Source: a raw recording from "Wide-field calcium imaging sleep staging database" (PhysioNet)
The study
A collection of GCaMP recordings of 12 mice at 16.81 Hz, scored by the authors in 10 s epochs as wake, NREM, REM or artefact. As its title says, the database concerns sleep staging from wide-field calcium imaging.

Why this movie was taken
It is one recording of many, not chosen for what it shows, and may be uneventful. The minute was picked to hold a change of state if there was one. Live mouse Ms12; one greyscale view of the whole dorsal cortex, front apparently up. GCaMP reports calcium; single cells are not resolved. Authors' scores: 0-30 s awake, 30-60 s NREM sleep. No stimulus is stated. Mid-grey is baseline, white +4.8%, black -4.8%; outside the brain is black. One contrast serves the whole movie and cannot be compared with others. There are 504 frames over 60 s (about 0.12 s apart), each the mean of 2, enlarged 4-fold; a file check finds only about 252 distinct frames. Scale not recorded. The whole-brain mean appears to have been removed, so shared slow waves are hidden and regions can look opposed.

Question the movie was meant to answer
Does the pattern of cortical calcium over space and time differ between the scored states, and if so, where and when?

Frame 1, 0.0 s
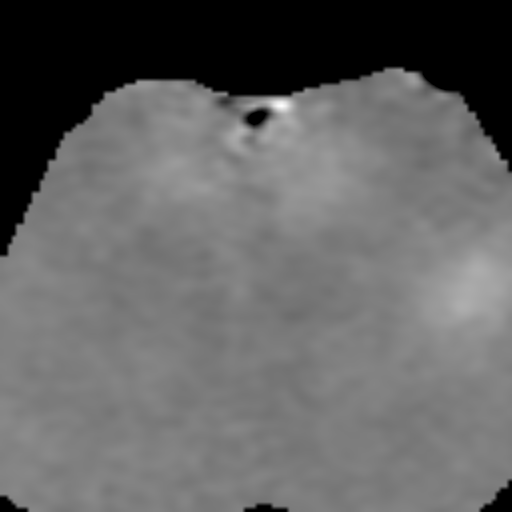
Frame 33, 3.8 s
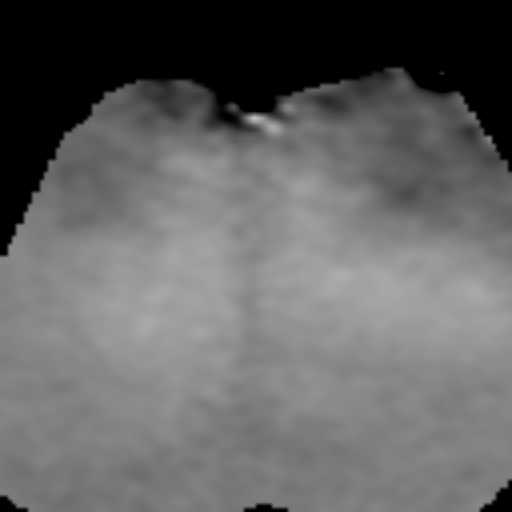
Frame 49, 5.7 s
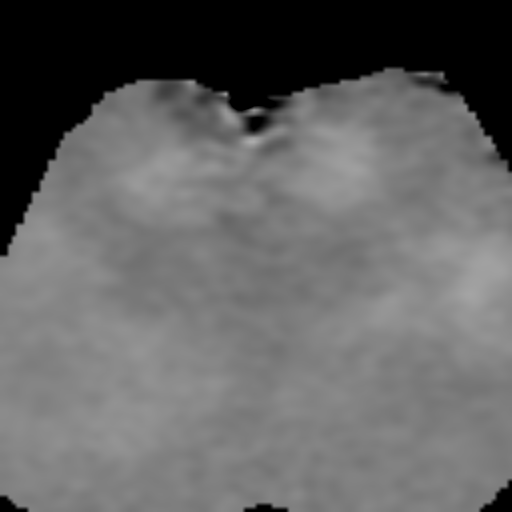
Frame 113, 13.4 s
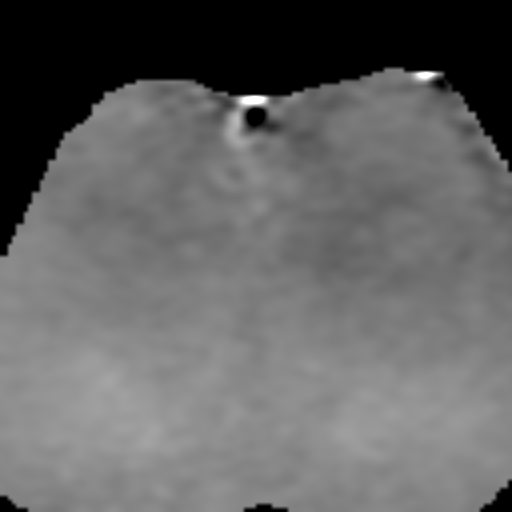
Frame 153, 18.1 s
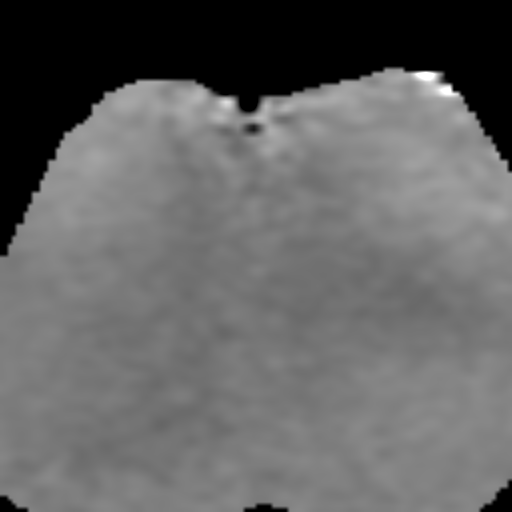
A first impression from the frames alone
A one-sided lateral patch recurs together with a bilateral frontal pair, suggesting a three-node sensorimotor motif. Seen: the compact lateral patch returns to much the same place. At 0.0, 5.7, 9.5-9.6, 27.4 and about 56.1-56.4 s it coincides with raised medial frontal cortex on both sides. At 27.3 s it stands out on an almost flat cortex just before the frontal areas rise at 27.4 s, and at 0.0 and 5.7 s it is present as anterior elevations begin. The notes treated it as an independent local event, but the co-occurrence suggests a linked set. Known: whisker and lateral somatosensory cortex is strongly connected with motor cortex. Inference: lateral sensory activity, perhaps from whisker or face input or movement, may recruit motor cortex bilaterally. The motif occurs in both scored states. It is not invariable: at 30.7-30.8 s the patch appears with the anterolateral area of that side low. The missing partner may simply be poorly viewed at the other edge.

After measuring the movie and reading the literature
Lateral patch joins a known bilateral sensorimotor network
A small spot at the side of the right cortex lit up together with motor areas on both sides in 5 of 7 events in this minute, but its left-hand twin was also active more often than chance, so this looks like the known two-sided somatosensory-motor network and not a new one-sided pattern.

What could not be tested comes first: there is no raw mean, reflectance channel, atlas or video, so area names, cause and direction are inference.

The first reader saw a compact patch at the side of one hemisphere recurring with a pair of frontal areas, and proposed a three-node sensorimotor motif. The co-occurrence is real but not constant. Both frontal areas are in their top quarter at 5 of 7 patch events (chance 18%, p=0.002). Because regions were chosen in this minute, the fairer test is three other recordings of the same mouse: 9 of 20 against 2.9 expected (p=0.0004), though singly only one of the three is significant. The link survives regression on five control regions, so global-mean removal alone is an unlikely source. Averaging and smoothing cannot create separate distant foci. The frontal areas do share a little signal with the flickering frontal edge (0.26, 0.12); the patch does not.

Two details need correcting. First, the motif is not one-sided on average. The patch's seed map contains a homologous left focus (r=0.51). In the held-out recordings it is high at 11 of 20 patch events (p=0.004); in the main movie alone, 4 of 7 (p=0.066). It is less than half as strong. The coupling is loose: all four nodes coincide at 8 of 27 events in this mouse. In Ms6, where both lateral areas fluctuate equally, the opposite side was high at 5 of 5 events triggered from either side, and frontal cortex on both sides at 3 of 5 and 4 of 5. Ms10 does not show the network. So the claim covers two of three mice viewed. Only 9.6 s and the first frame fit a one-sided patch with both frontal areas.

Second, at 27.3 s the patch does not precede frontal cortex by a frame: they rise in the same frame. The average lead of 28 to 41 ms is below the 119 ms frame, and elsewhere intervals often include zero. At 30.6 s frontal cortex is raised one frame earlier and then falls.

The left frontal link vanishes once right frontal activity is accounted for in Ms12, but not in Ms6. This suggests, as inference, mainly same-side sensory-motor coupling.

Such a layout is expected. An eLife study found that spikes from a single barrel cortex neuron mark barrel and motor cortex in both hemispheres (PMC5328594). Nothing substantial remains as new. The source paper could not be found.

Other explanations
1. Truly one-sided lateral event recruiting motor cortex bilaterally: about 10%. For: left flat at 0.0 and 9.6 s with both frontal areas raised; small patch lead. Against: left homologue above chance in held-out recordings (11 of 20, p=0.004). Only 3 of 27 Ms12 events had both frontal areas high with the left lateral below its median, plus frame 1.
2. Global-mean removal: about 4%. It can make regions rise together when others fall, and it hides shared waves. Against: control-region regression keeps the link and foci are compact. The raw mean cannot be restored, so this is reduced, not excluded.
3. Motion, window edge, averaging or haemodynamic artefact: about 6%. Two-frame averaging and spatial smoothing blur lags but cannot place separate foci in far regions. Patch correlates negatively with frontal-edge (-0.20) and corner (-0.30) flicker, though left frontal correlates +0.26 and right frontal +0.12 with the frontal edge, which counts somewhat against clean frontal signals. Residual blood signal is untestable here.
4. Movement or whisking driving both areas: compatible with the best explanation, untestable without video.

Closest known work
Nearest: PMC5328594 (eLife 2017), opened as passages, a check. Same: spikes of a single right barrel cortex neuron yielded a GCaMP map with 'strong and specific' signal in barrel and motor cortices of both hemispheres; barrel units were consistently linked to barrel and motor cortex plus homotopic areas, and the text ties this to seed maps and axonal projections. Differs: triggered on spikes, not on a mesoscale patch; no scored sleep in the passages read. Left as new: only that it is seen in a minute scored wake then NREM, which is not a new phenomenon.
PMC5648115 (PLoS One 2017), opened as passages, a check. Same: Thy1-GCaMP6 seed maps after global signal regression, including awake. Differs: wake against anaesthesia; no lateral-patch event analysis in the passages.
PMC12871110 (preprint), opened as passages, a check. Same: cortex-wide calcium motifs include symmetric and asymmetric ones, and one runs from lateral to medial somatosensory and motor cortex. Differs: mutant mice, movement-related.
PMC11469677, not opened, abstract only, a check: long-range axons of whisker somatosensory cortex, a lead.

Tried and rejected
Exact mirror point (9,70) as the left partner: moderate correlation (0.41 high-passed); the seed-map focus is (14,68).
High-pass at frame 1: edge effect reversed the patch value, so raw values were used.
Left-triggered events in Ms12: 11 events, 4 with both frontal areas high, significant in no movie.
Artefact test: edge flicker has no positive link to the patch, but a weak positive one to the frontal areas.
Directionality: sub-frame lags only; several intervals reach zero, and fc2 left frontal is -1 ms.
Ms10 was quantified on the second pass and does not show the network; its bright right edge and two masked holes limit it.
Could not be run: restored global mean, reflectance, whisker or face video, tilted view.

